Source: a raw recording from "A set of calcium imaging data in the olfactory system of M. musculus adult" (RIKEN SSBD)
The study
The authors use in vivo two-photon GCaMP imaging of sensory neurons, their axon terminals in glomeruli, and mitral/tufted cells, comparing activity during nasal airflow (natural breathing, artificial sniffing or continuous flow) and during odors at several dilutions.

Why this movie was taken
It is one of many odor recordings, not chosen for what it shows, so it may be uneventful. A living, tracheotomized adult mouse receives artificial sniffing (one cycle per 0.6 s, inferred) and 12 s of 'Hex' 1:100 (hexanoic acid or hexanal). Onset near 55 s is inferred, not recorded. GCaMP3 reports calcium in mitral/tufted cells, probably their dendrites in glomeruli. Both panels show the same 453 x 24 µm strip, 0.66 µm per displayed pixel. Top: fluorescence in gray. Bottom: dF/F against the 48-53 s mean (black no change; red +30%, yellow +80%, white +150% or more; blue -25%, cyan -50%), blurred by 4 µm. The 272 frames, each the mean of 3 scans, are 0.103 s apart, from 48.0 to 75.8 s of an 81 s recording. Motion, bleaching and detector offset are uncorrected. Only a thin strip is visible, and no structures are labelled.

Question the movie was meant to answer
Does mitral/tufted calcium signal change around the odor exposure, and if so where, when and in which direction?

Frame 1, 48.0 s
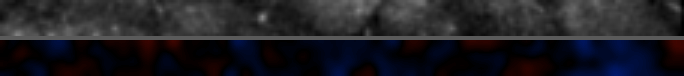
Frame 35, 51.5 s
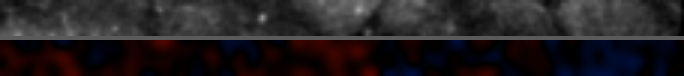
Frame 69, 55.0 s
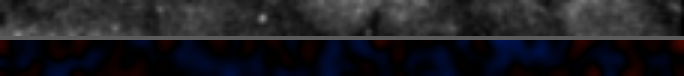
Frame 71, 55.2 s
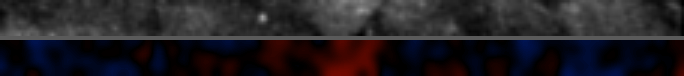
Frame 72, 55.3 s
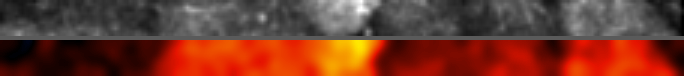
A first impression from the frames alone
Odor shifts the sniff phase of two glomeruli differently, and the shift continues after odor. Frames: strip-end peaks lead mid-strip peaks by about 0.1 s under airflow, nearly zero at first in odor, about 0.11-0.12 s late in odor and 0.2-0.24 s afterwards. Late in odor the strip-end peak advances while mid-strip timing holds, so a change in the sniff itself cannot account for that part. Knowledge: mitral/tufted sniff phase carries odor information and depends on drive and inhibition. Inference: relative phase may carry a trace of recent odor for seconds, even while mid-strip amplitude is steady. Sampling is 0.103 s, so the shifts are one to two samples and rest on averages over many cycles.

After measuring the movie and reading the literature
One glomerulus's sniff timing drifts during and after odor
In all four trials from one place in one mouse's olfactory bulb, one patch responded about a tenth of a second earlier in the sniff by the end of a 12-second odor than at its start, compared with a neighbouring patch, and the altered timing lasted at least 8 seconds after the odor; the cause is not known.

Not testable here: there is no blank trial, sniff trigger, cell label or second animal. All evidence is four trials of one field with one odor and dilution. Cause and mechanism are therefore untested.

In the olfactory bulb each sniff produces a burst of activity, and when in the sniff each glomerulus responds is thought to help identify odors. The first reader claimed that odor shifts the sniff timing of two glomeruli differently and that this outlasts the odor. The pixels support it in 4 of 4 trials.

Under airflow the strip end peaks 74 ms before mid-strip. At odor onset the lead shrinks to 22 ms. During 12 s of odor it grows to 126 ms, then to 222 ms just after odor, and is 176 ms at 71-76 s. In the last window it is 108-175 ms, above airflow in all four trials, though the tail is noisy. The lead is again 78-81 ms before odor in trials 2-4, and there is no consistent drift within airflow.

The strip end also advances by 59-88 ms against a third region, so mid-strip is not the cause. But mid-strip is not perfectly steady: it drifts 23-33 ms later against that region, jumps about 109 ms earlier at onset and partly returns afterwards. About half of the increase at odor offset is mid-strip's own shift.

A single sniff change cannot explain shifts that differ in direction between regions. Saturation, gamma, assumed period and fitting choices change lags by at most about 11 ms, background by 17 ms, and injected delays are recovered. Averaging three scans smooths all regions alike and cannot create a growing lag.

Indicator kinetics are unlikely: linear ones cannot change phase differences, and a toy saturating indicator shifted earlier with stronger drive, whereas the strip end moves earlier as its signal falls. Late after odor its mean is at baseline, yet its phase is about 149 ms earlier than before.

Two mechanisms remain. Inhibition may retime one population, or two sources with fixed timing may change balance. The strip end shifts uniformly in odor, but its parts differ by up to 63 ms late after odor, so mixed sources are quite plausible. Faint residual odor could contribute after offset.

The interpretation is partly supported: a trace in relative timing is seen; that it carries information is untested, and mid-strip modulation also stays doubled in 3 of 4 trials.

The nearest paper opened, PMC7378796, shows mitral phase advance that grows with drive. Post-odor activity lasting seconds is known (PMC13066794). Left as possibly new is an advance that builds while the signal falls and outlasts the odor. The likely source paper, Iwata et al. 2017, could not be read and may show it.

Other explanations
1. Changing mixture of two fixed-phase sources (e.g. mitral and tufted dendrites) in END. Common-phase part 0.55 to 0.24 and a part at -185 ms 0.19 to 0.38-0.42 reproduce the data, but many phase pairs fit equally, so this is not a test. Uniformity in odor disfavours side-by-side sources; after odor subregions differ by up to 41-63 ms, so they are not excluded there. About 0.45; a mechanism within the best explanation.
2. GCaMP3 kinetics. A shared linear indicator cannot change phase differences at one frequency (mathematics). After nominal deconvolution END still advances about 70 ms and MID moves about 15 ms later. Against my reading, saturation did move the peak by tens of ms in a toy model, but earlier with stronger drive, opposite to END. About 0.05.
3. Sniff or frame-clock change: excluded as the whole cause by region-specific shifts; matters for absolute phase. About 0.03.
4. Residual odor or odor released from mucosa or tubing. LEFT modulation drops from about 0.44 to at most 0.03, but faint residue acting on sensitive glomeruli is untested. Post-odor part only; about 0.2 as a contributor.
5. Bleed-through of neighbours' light: LEFT and MID modulation fall about 14% and 9% while END's common-phase part halves. About 0.05.
6. Projection, averaging or excerpting: each frame averages 3 scans, a 0.1 s smoothing identical for all regions, which cannot create a growing lag; the dF/F colour panel and its blur were not used; the fixed strip has no projection. Gamma, clipping and window choice were tested. Out-of-focus mixing in depth within the strip remains possible. About 0.03 as the whole cause.

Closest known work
Nearest opened: PMC7378796: putative mitral cells of anesthetized mice fire earlier in the sniff in excitatory odor responses (268.6 to 206.7 ms), more so with stronger drive; tufted timing is constrained. Same: phase advance in odor. Left as new: the advance builds over 12 s while signal declines, and outlasts the odor.
PMC8059884 (opened): glutamate input and MT calcium facilitate, adapt or are suppressed over successive inhalations, glomerulus by glomerulus. Differs: amplitude rather than phase in the passages read.
PMC13066794 (opened): inverted post-odor activity in mouse bulb glomeruli lasts seconds, up to a minute. Differs: population amplitude patterns, not sniff phase, in the passages read.
PMC4672005 (opened): adapted responses resemble those to lower concentration, and lower concentration delays responses by a few ms. Differs: END shifts earlier, by about 100 ms.
PMC6597857 (opened): artificial-inhalation latencies at 0.25 Hz to minimise adaptation.
Iwata et al. 2017: not available.

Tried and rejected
Rejected as causes: duplicate frames and saturation; gamma, assumed period, harmonic and trend choice; baseline drift in airflow; pre-odor sniff-locked motion and slow drift; far-left background; linear indicator kinetics; MID alone as a moving reference. Not rejected: intermixed sources and faint residual odor. Uninformative: mixture-phase estimation; post-odor phases of LEFT, R2, R3, too weak. The first window analysis failed on a coding error (rerun).

